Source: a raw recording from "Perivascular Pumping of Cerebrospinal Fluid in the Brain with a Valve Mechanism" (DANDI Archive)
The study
The authors used two-photon microscopy in living mice to film penetrating branches of the middle cerebral artery at two depths (0 and 100 µm), with whisker air puffs to study the blood-flow response to neural activity. The study asks how arterial wall motion could pump cerebrospinal fluid along the spaces around these vessels.

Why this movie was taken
It is one of many similar recordings from several mice, not chosen for what it shows, and may be uneventful. Female C57BL/6JRj mouse, 87 days old; deeper plane, 100 µm (from the session name; the stock description says 0 µm). FITC dye in the blood makes vessel lumens bright, so their width reports diameter; the vessel wall and surrounding fluid are not labelled. One grayscale panel: the round profile near the centre is the penetrating artery in cross-section; the other vessels are not identified. Baseline 0 to 30 s, air puffs 30 to 60 s, no stimulus 60 to 89 s (protocol timing). There are 178 frames, each averaging 57 raw frames (0.5 s), so heartbeat pulsation is not resolved. Contrast is fixed; motion and bleaching are uncorrected. Scale not recorded; comb-like edges are a scan artefact.

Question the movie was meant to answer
Does the artery's lumen diameter change in relation to whisker stimulation at this depth, and if so, when and how?

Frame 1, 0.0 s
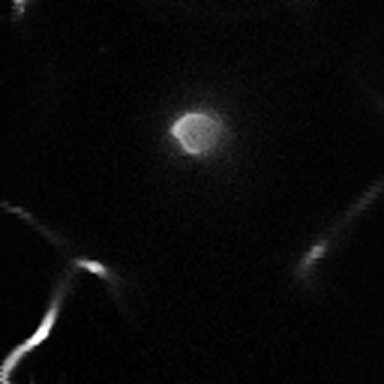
A penetrating branch of the middle cerebral artery, cut nearly crosswise as it dives through the cortex, carries blood from the pial surface to deeper capillary beds. FITC-labelled plasma fills its lumen. Endothelium, a contractile sleeve of smooth muscle, the perivascular fluid space and astrocyte endfeet should lie in the unlabelled dark surround. Smooth muscle tone sets lumen width: in other work, active neurons and their neighbours release signals that relax the muscle, dilating the artery within a second or two and raising local flow. Dilation would also push the wall into the fluid space, which is why the study follows wall motion. Whisker puffs, due at 30 s, will test that response here.

At this first baseline moment the artery is open and perfused, its lumen rounded but drawn to a blunt corner on one flank, perhaps a branch origin or an oblique cut. The lumen is brighter along that flank than in its core, probably because dye-excluding red cells travel centrally and leave a plasma-rich layer at the wall, though tilt could contribute. Thin, probably capillary, vessels run well away from it, consistent with the capillary-poor zone known around cortical arteries. One frame cannot reveal tone, so this width serves only as a reference.

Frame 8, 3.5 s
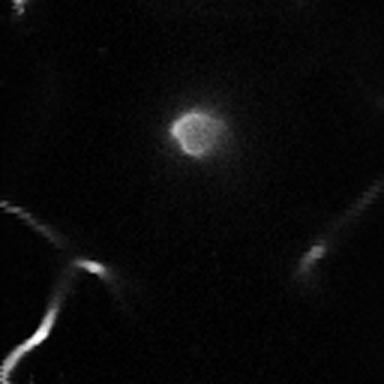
The artery widens slightly in these first seconds, so its smooth muscle is probably relaxing a little, with no stimulus yet due. Its diameter is flat until about 1.5 s, then grows to about 6% above the starting width by 3.5 s, with the largest step in the last half second. Both axes widen, which sideways tissue movement cannot produce, and the gain is well above the variation of about 1% or less between the first few moments. One small step is not vasomotion, known in cortical arteries at roughly 0.1 Hz, and tissue or optics settling as the recording starts could contribute.

The thin, probably capillary, segment leading to the junction brightens and dims by tens of percent between half-second moments, while neighbouring vessels change by about 15% at most. A varying load of dye-excluding red cells would do this in one branch; a depth shift would more likely touch several vessels. The flicker does not follow the artery's steady widening, so it is a poor guide to arterial tone.

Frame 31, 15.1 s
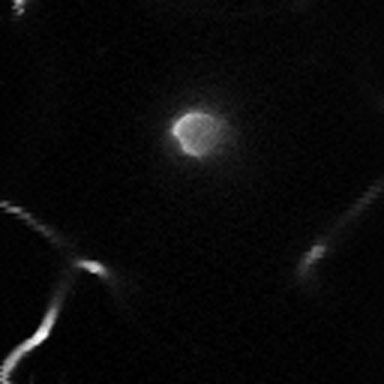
The artery holds nearly the same calibre through the middle of the baseline, so its smooth muscle is probably keeping a steady tone. Its diameter swells by only 1 to 2% up to about 10 s and eases back by 15 s. That is one weak, slow undulation, barely larger than the variation between moments, so any 0.1 Hz vasomotion is very small here, although one cycle's worth of time cannot exclude slower or irregular changes.

The blunt corner persists and the hollow below it keeps its depth, which favours fixed anatomy or an oblique cut over a local contraction. The opposite flank fades gradually into the surround, probably because the vessel is tilted, so its position is less certain and the separation of upper and lower edges is a better guide to wall movement. The neighbouring, probably capillary, vessels keep their paths. The thin segment leading to the junction flickers by 30% or more while the artery hardly changes, so changing red-cell content is a likelier cause than arterial tone.

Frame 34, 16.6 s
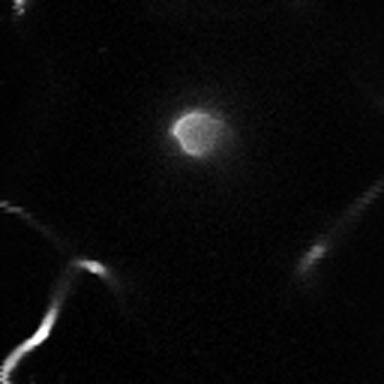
The artery still holds its resting calibre to within about 2%, so its smooth muscle shows no visible change in tone over this 1.5 s of baseline. The hollow below the blunt corner keeps its depth, so there is no sign of a local contraction of the wall.

The main change lies in the capillary-sized vessels. The thin segment leading to the junction keeps its dye signal until about 16.1 s, then loses about half of it by 16.6 s, while the thicker connected segment stays bright and the faint one beyond the junction is, if anything, slightly clearer. Dye loss or bleaching should dim them together, so a local cause is more likely: more dye-excluding red cells in that branch, or a small depth shift taking one segment out of focus. The artery's unchanged width gives no support to a shift. Half-second averages cannot resolve single red cells, so neither can be excluded, and the dimming does not show constriction.

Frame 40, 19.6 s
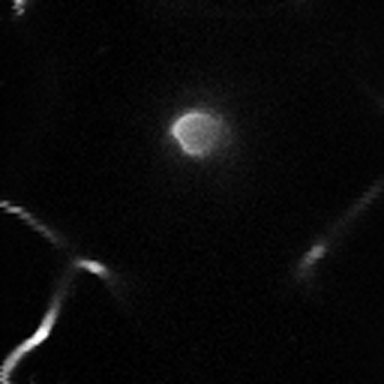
The artery keeps its resting calibre to within about 2% over these three seconds, and its outline holds its shape, so its smooth muscle shows no visible change in tone about 10 s before the puffs are due.

The thin, probably capillary, segment leading to the junction recovers a little dye signal at 17.1 s, is faintest around 18.1 s, then brightens almost threefold by 18.6 s and stays clear through 19.6 s. Its path is unchanged and the dye returns within about half a second, so plasma still fills it and neither bleaching nor lasting closure explains the dimming. The faint segment beyond the junction and the separate capillary stay within about 10% through these swings and show no consistent opposition to them. That makes a depth shift less likely and changing red-cell content in this branch more likely, though half-second averages cannot show the cells. With the artery steady, these flickers probably do not reflect upstream dilation.

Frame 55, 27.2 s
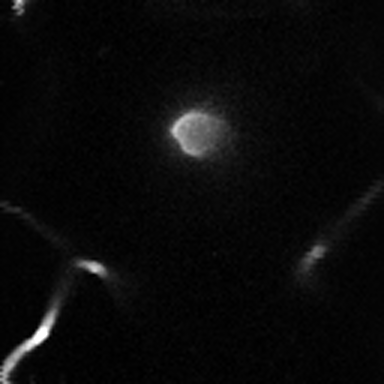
The artery ends this stretch, about 3 s before the puffs are due, at a calibre it has held to within about 1% over most of the past 12 s, so its smooth muscle is probably keeping a very steady tone. It is about 5% wider than in the first second of the recording, but that gain was complete by 3.5 s. No 0.1 Hz vasomotion stands out, and the hollow below the blunt corner keeps its depth. The late baseline is therefore a clear reference: a puff response of only a few percent should be visible.

The thin, probably capillary, segment keeps its dye signal to 22.1 s, dims for about 1.5 s, is bright again at 24.1 s, and then loses nearly two thirds of its signal between 26.7 and 27.2 s. The bright junction segment and the separate capillary across the field hardly change at these moments. Such abrupt swings in one branch fit changing red-cell content better than a depth shift. A vessel at the very edge of the field also begins to brighten from about 26 s, perhaps an early slow drift of the tissue.

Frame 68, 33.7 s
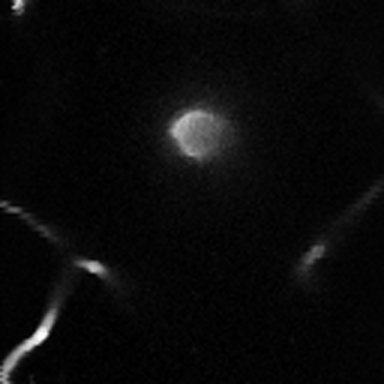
The artery begins to dilate about 3.5 s into the scheduled puffs, so its smooth muscle is probably relaxing in response to signals from active neurons. Its diameter stays within about 1% of the baseline width through 32.7 s, is barely larger at 33.2 s and jumps to about 6% above baseline at 33.7 s, several times the variation seen over the previous 15 s. The upper and lower edges part by about 7%, and the lower and diffuse flanks move outward while the blunt corner hardly moves. In other work, whisker puffs dilate penetrating arterioles to a first peak within 5 s [PMC9780254], so the delay is plausible.

The vessel at the edge of the field has brightened steadily since about 26 s, before the puffs, so slow depth drift may be under way; a gradual drift would not widen the artery within half a second. The thin, probably capillary, segment flickers as before, with a deep dip at 30.7 s, and is clear but not unusually bright at 33.7 s. It gives no evidence of increased flow.

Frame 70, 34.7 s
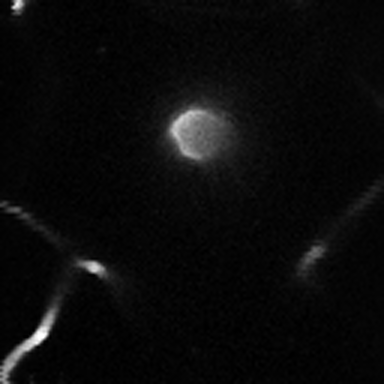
The artery is now clearly dilated, about 4.7 s into the scheduled puffs. Its diameter climbs from 6% above baseline at 33.7 s to 13% at 34.2 s and 14% at 34.7 s, which enlarges the lumen's cross-section by about 30%. Opposite edges move apart in both axes, so sideways tissue movement cannot explain it, and smooth muscle relaxing under signals from active neurons is the likeliest cause. The wall is now pressing into the perivascular space.

The widening is not quite even. The flank below the blunt corner moves outward nearly as far as the other sides, whereas the corner itself moves only about half as far, perhaps because a branch or neighbouring tissue holds it. The junction stays in place, but the separate capillary across the field shifts slightly along its path and its shaft dims by about 10% as the artery swells. The dilation may be deforming nearby tissue, or a small depth shift may accompany it. The thin, probably capillary, segment only flickers, as in baseline.

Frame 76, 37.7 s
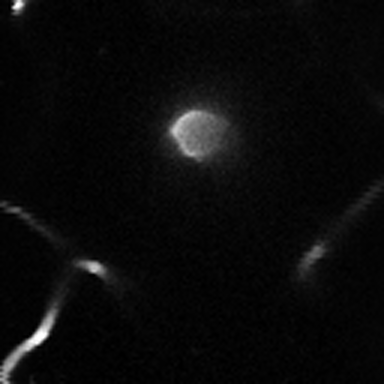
The artery reaches its peak and begins to return, so its smooth muscle is probably regaining tone while puffs are still scheduled. Its diameter stays 13 to 14% above baseline until about 35.7 s, then falls gradually to about 8% at 37.7 s. It has lost less than half of its gain and remains clearly dilated. The fall is slower than the rise: 13% was gained in about 1.5 s, while 6% is lost over 3 s. In other work, a first peak to whisker puffs is also followed by a partial return, before a second, slower dilation if stimulation lasts [PMC9780254].

All sides draw in, the upper edge most, while the outline below the blunt corner keeps nearly its baseline form. As the artery narrows, the separate capillary moves part of the way back along its path and its shaft regains brightness, so its displacement follows the arterial wall. The thin, probably capillary, segment shows only baseline-like flicker and adds no evidence of increased flow.

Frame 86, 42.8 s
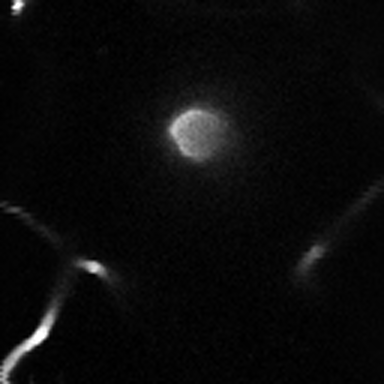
The artery finishes its first return and then dilates again, with puffs still scheduled. Its diameter falls steadily from 8% above baseline at 37.7 s to about 4% at 41.2 s, never reaching the baseline width, then turns upward and reaches 11% at 42.8 s, with most of the rise in the last half second. Smooth muscle regaining tone and then relaxing afresh is the likeliest explanation. The two steep rises are about 9 s apart, roughly the pace of slow vasomotion, but two events cannot establish a rhythm or tie the second to the puffs.

Nearly all sides move outward together, and the separate capillary again shifts along its path while its shaft dims, as it did during the first dilation. The thin, probably capillary, segment is clearest at 40.2 s and dim before, during and after the artery turns, so its flicker does not track the widening and does not support a depth shift as the cause. The artery has stayed at least about 4% wider than baseline since the first dilation, perhaps a small sustained response.

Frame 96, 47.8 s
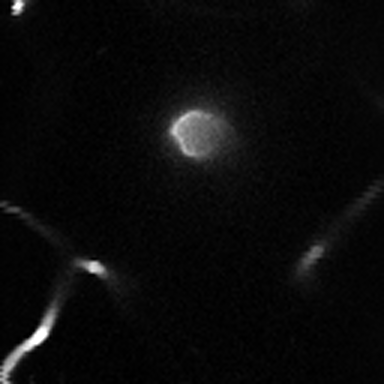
The artery completes a second dilation and returns from it, so its smooth muscle again relaxes quickly and regains tone slowly. Its diameter peaks 14% above baseline at 43.3 s, stays near 13% to 44.3 s, and then falls to about 7% at 47.8 s. The upper and lower edges, about 15% farther apart than in baseline at the peak, lose roughly 8 to 9% of that. This second peak matches the first in size and comes 8.6 s later.

The junction stays in place, while the separate capillary shifts farther along its path at the peak and moves part of the way back as the artery narrows, its shaft dimming and then recovering. That coupling fits tissue displaced by the wall, though a small depth movement in step with it is not excluded; either way the thin segment's flicker does not follow the artery. Two similar dilations, each followed by an incomplete return, resemble slow vasomotion riding on a slightly dilated artery. Stimulation may promote it, but two cycles cannot show that.

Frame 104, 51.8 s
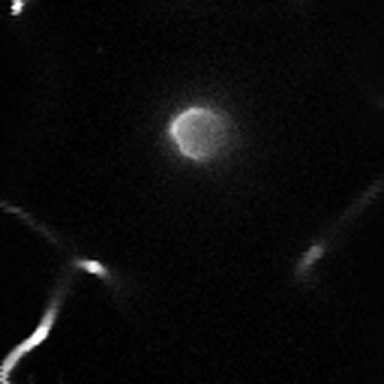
The artery dilates for a third time late in the scheduled puffs, so its smooth muscle is probably relaxing again. Its diameter eases to 5 to 6% above baseline between 48.8 and 50.8 s, rises to about 10% at 51.3 s and reaches nearly 17% at 51.8 s, already larger than either earlier peak. The upper and lower edges part by roughly 10%, and every flank moves outward, including the one below the blunt corner; the corner moves least. The low between dilations stays above baseline, as it did near 41 s.

With steep rises near 34, 43 and now 51.5 s, the case for a slow rhythm at about 0.11 to 0.12 Hz is stronger. The puffs may have brought it out, but nothing yet shows that they pace it, and each widening would press the wall into the perivascular space. The separate capillary shifts along its path once more and its shaft dims. The bright junction segment and the faint one beyond it have become 10 to 30% brighter since about 47 s, a slow change that does not follow the artery's fast rise, so depth drift or altered red-cell content is possible there.

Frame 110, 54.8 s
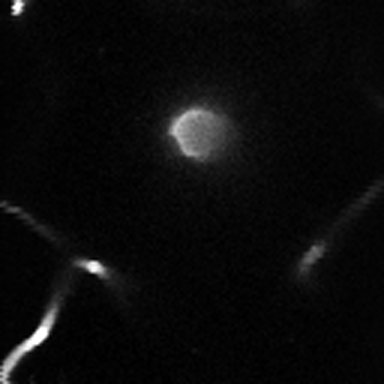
The artery peaks for a third time and begins to return while puffs are still scheduled. Its diameter reaches 18% above baseline at 52.3 s, the largest so far, and then falls steadily to about 10% at 54.8 s, so smooth muscle is probably regaining tone. The upper and lower edges come together by about 6% from the peak and all flanks draw in, so this is a narrowing of the whole lumen rather than a local change at the corner. The loss of nearly half the peak gain in 2.5 s makes it the fastest return yet, though still slower than the rise before it.

The separate capillary moves part of the way back along its path as the artery narrows. The bright segments at the junction stay brighter than in baseline, and the thin segment remains dim until it brightens again at 54.8 s; neither follows the arterial wall closely. The artery has remained 4% or more above its baseline width since it first dilated, so a small sustained component seems to underlie the larger swings, unless slow depth drift contributes to it.

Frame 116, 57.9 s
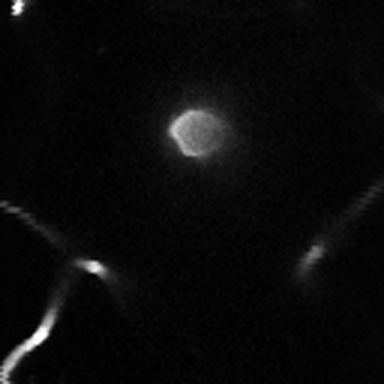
The artery keeps narrowing after 54.8 s, so its smooth muscle is probably still regaining tone from the third dilation, about 2 s before the puffs are due to end. Its diameter falls gradually from about 10% to just under 7% above baseline by 57.9 s, and the upper and lower edges come together by about 6 to 7%. The upper and lower sides do most of the moving, while the blunt corner stays nearly still.

The junction and the separate capillary change little in brightness, and the separate capillary eases back along its path, as in the earlier returns. With lows near 41 and 50 s and a third being approached now, slow vasomotion at about 0.11 Hz gains support. Because this narrowing precedes the scheduled end of stimulation, losing the stimulus cannot be its cause. The lumen is still wider than in baseline, so it is returning toward a slightly dilated level rather than to its resting width.

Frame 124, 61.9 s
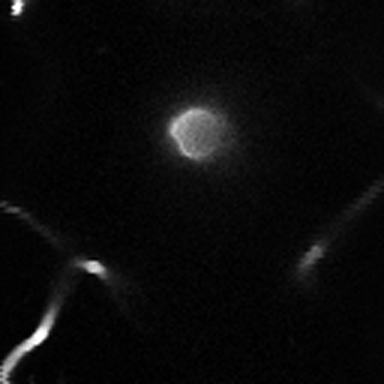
The artery dilates for a fourth time, just after the puffs are due to end, so its smooth muscle is probably relaxing again. Its diameter levels off near 5% above baseline from 58.9 to 60.9 s, then climbs to 9% at 61.4 s and 14% at 61.9 s. The upper and lower edges end roughly 9 to 10% farther apart than at 57.9 s. Every flank moves outward, including the one below the blunt corner, while the corner moves least.

Dilations starting near 33.5, 42, 51 and now 61 s fit a slow rhythm at about 0.11 Hz, though this last interval is slightly longer. A delayed response to the last puffs, or a reaction to their stopping, could also contribute; a rhythm that outlasts stimulation would argue against the puffs pacing it. The faint segment beyond the junction does not clear as the thin one dims, so nothing in these vessels suggests that a depth shift is making the artery look larger. The separate capillary shifts only slightly along its path so far.

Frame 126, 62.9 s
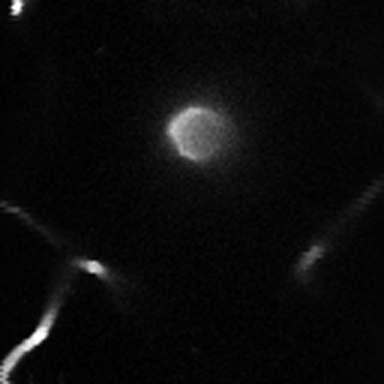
The artery keeps dilating into the first seconds after the puffs are due to end, so its smooth muscle is still relaxing. From 61.9 to 62.9 s its diameter rises from 14% to 19% above baseline, the largest of the recording so far, enlarging the cross-section by about 40%. Both axes gain about 5%, so opposite sides are moving apart, which a sideways shift of the tissue cannot do. The blunt corner, which moved outward by about half to two thirds as much as the other sides in the earlier dilations, now moves farther than before, and the flank below it keeps pace with the rest.

The separate capillary makes its largest shift along its path and its shaft is dimmest, about 20% below baseline, as the artery is widest. This repeats what happened in each earlier dilation, so tissue pushed by the wall, or a depth movement in step with it, is likely. A delayed response to the last puffs and a larger swing of the slow rhythm both remain possible.

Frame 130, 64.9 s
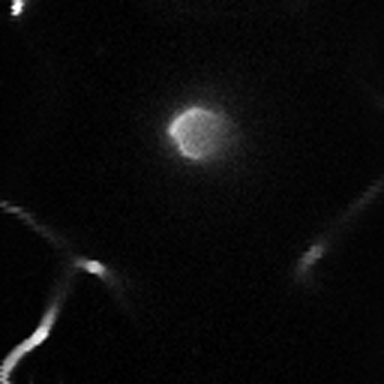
The artery starts to return at once from its fourth dilation, so its smooth muscle is probably regaining tone from about 3 s after the puffs are due to end. Its diameter falls steadily from 19% above baseline at 62.9 s to 18% at 63.4 s, 16% at 64.4 s and 14% at 64.9 s, without a plateau. The upper and lower edges come together by about 5%, and all flanks draw in, including the blunt corner. At 64.9 s the lumen is still as wide as at the first two peaks.

A sharp peak near 63 s followed by an immediate, gradual return has the form of the three earlier dilations, which fits a further swing of the same slow rhythm better than a lasting delayed response. The separate capillary begins to move back along its path and its shaft stays dim while the artery is still wide. The thin, probably capillary, segment is slightly clearer at 64.9 s, which is within its usual flicker and says nothing about arterial tone.

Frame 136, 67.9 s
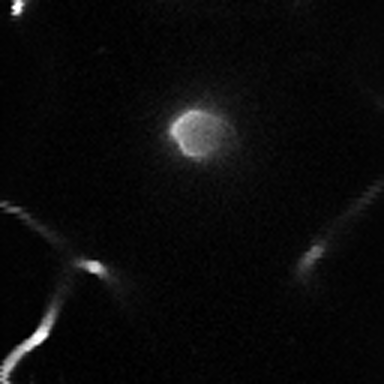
The artery continues its return from the fourth dilation, so its smooth muscle is probably still regaining tone. Its diameter falls gradually from about 14% above baseline at 64.9 s to 9% at 67.9 s, and the upper and lower edges come together by about 5 to 6%. All sides draw in together, which cannot be a sideways tissue shift. The decline is slow and smooth, and the lumen is still clearly wider than in baseline, so the return is not yet finished.

The separate capillary moves part of the way back along its path and its shaft brightens toward its baseline level, again following the arterial wall. The thin, probably capillary, segment recovers to near its baseline signal. This cycle runs almost entirely after the scheduled puffs, so ongoing puffs are not needed to complete it. Stimulation might still have started the sequence of swings, which was absent from the baseline.

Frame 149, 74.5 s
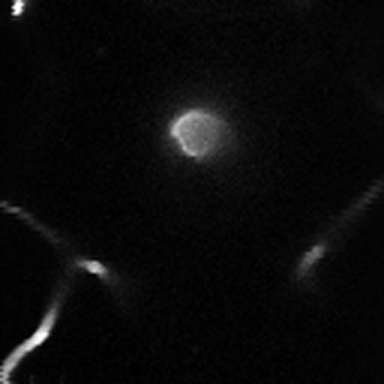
The artery finishes its return and then stays drawn in, so its smooth muscle is probably holding its regained tone. Its diameter falls from 9% above baseline at 67.9 s to about 4% at 70.4 s and then stays at 4 to 6% through 74.5 s. The slow return took about 7.5 s from the peak, against about 2 s for the rise. The lumen settles at the level it reached between dilations, not at its baseline width.

Earlier dilations peaked 9 to 10.5 s apart, so a fifth peak would have been due by about 73.5 s, and none appears. Variations of 1 to 2% in this stretch are no larger than those between moments. The missing dilation weakens the idea of a steady rhythm that outlasts the puffs. Stimulation might have supported the oscillation, or spontaneous vasomotion may simply have paused; a late dilation is still possible. The separate capillary has moved part of the way back along its path, and the thin segment now flickers less than it did in baseline, for which the artery offers no clear cause.

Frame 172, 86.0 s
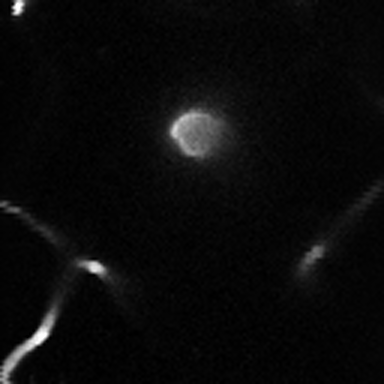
The artery stays drawn in, so its smooth muscle is probably holding its tone to nearly the end of the recording. Its diameter drifts slowly from 4 to 5% above baseline to about 3% by 86.0 s, with only 1 to 2% variation around that trend. The decline is too gradual to be a new cycle of vasomotion; it looks more like the tail of the return, with a small excess over the baseline width still present.

No late dilation appears, and one of the earlier size would be hard to miss because each took 6 s or more to subside. With about 16 s of quiet since 70.4 s, the four large dilations cluster between about 33.5 and 70 s, three of them within the scheduled puffs and the last just after. That favours stimulation having supported them rather than a free-running rhythm, although one trial cannot exclude a spontaneous bout. The vessel at the edge of the field remains far brighter than before the puffs, so slow depth drift may contribute to the small excess in arterial width.

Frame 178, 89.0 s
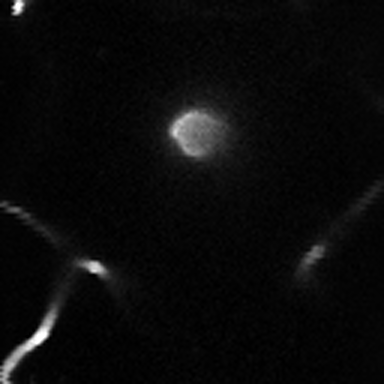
The artery ends the recording at nearly the calibre of 86.0 s, about 2 to 3% above its late-baseline width, so its smooth muscle is probably still holding its tone. Differences between these last moments are within the usual variation, and the capillaries keep their paths.

No fifth dilation appears in the 18 to 19 s since the last return ended. For the lumen at this depth, this trial therefore shows four large dilations of about 14, 14, 18 and 19%, peaking at 34.7, 43.3, 52.3 and 62.9 s, with lows of about 4 to 6% between them. Each rises within about 2 s and subsides over 6 to 8 s. The first begins about 3.5 s after the scheduled start, and none of comparable size occurred in baseline. Their timing is compatible with an evoked response followed by slow vasomotion that stimulation promotes; repeated trials would be needed to tell this from spontaneous bouts. The perivascular fluid is unlabelled, so any pumping by these wall movements remains untested here.

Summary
A penetrating artery supplies deeper capillaries, and smooth muscle tone sets its lumen width. Active neurons are known to relax this muscle; any dilation would press the wall into the surrounding fluid space.

In baseline the lumen widened by about 6% in the first 3.5 s, then stayed within 2 to 3%, and within about 1% for most of the 15 s before the puffs. About 3.5 s after their scheduled start it dilated abruptly. Four dilations followed, peaking at 34.7, 43.3, 52.3 and 62.9 s, about 14, 14, 18 and 19% above late baseline. Each rose within about 2 s and subsided over 6 to 8 s.

Between them the artery stayed 4 to 6% wider than late baseline. It finished the last return by about 70 s and ended 2 to 3% wide. Slow depth drift may add to this small lasting excess: a vessel at the field's edge brightened about 2.5-fold from 26 s onward.

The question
Yes, the lumen changes in relation to the puffs at this depth. It dilates in both axes from 33.2 to 33.7 s, swings repeatedly during the puffs, dilates once more just after them, and is quiet from about 70 s. Opposite edges separate, which excludes simple sideways movement, and the capillaries' flicker and slow drift do not track the swings, so a depth shift is an unlikely main cause.

In five other recordings of this study, including this mouse at the surface, the artery also dilates to a first peak at 34 to 36 s. That makes an evoked first dilation likely, and other work finds a first peak within 5 s of whisker puffs [PMC9780254]. The later ones are less certain. The surface recording of this mouse also shows four, but arteries in other mice show fewer, and one dilates at about 85 s, long after the puffs. Slow vasomotion promoted by stimulation, a delayed response, arousal or a spontaneous bout all remain possible. Causation needs repeated puff and sham trials.

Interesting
1. The artery relaxes fast and tightens slowly: half of each rise takes under about 1 s, half of each return 2 to 4 s. Sure of the asymmetry in this trial. Simulations suggest that such dilations exchange fluid with the subarachnoid space without driving directional flow [PMC7441569]; labelled perivascular fluid would test it.

2. The dilations recur every 9 to 10.5 s, then stop. Stimulation may promote vasomotion. Low to moderate confidence; repeated puff and sham trials with spectral analysis of diameter would test it.

3. The artery widens unevenly, its blunt corner moving about half to three quarters as far as the other sides. A branch origin or stiff neighbouring tissue may tether it. Moderately sure of the pattern, unsure of the cause; depth stacks with labelled smooth muscle would test it.

4. The separate capillary shifts slightly along its path and its shaft dims by 10 to 20% in all four dilations, partly reversing each time, while the junction hardly moves. Arterial dilation may deform nearby tissue, as measured elsewhere during functional hyperemia [PMC7441569], or the optical plane may move with it. Sure of the timing, unsure of the cause; fast volumetric imaging with a static tissue label would separate them.

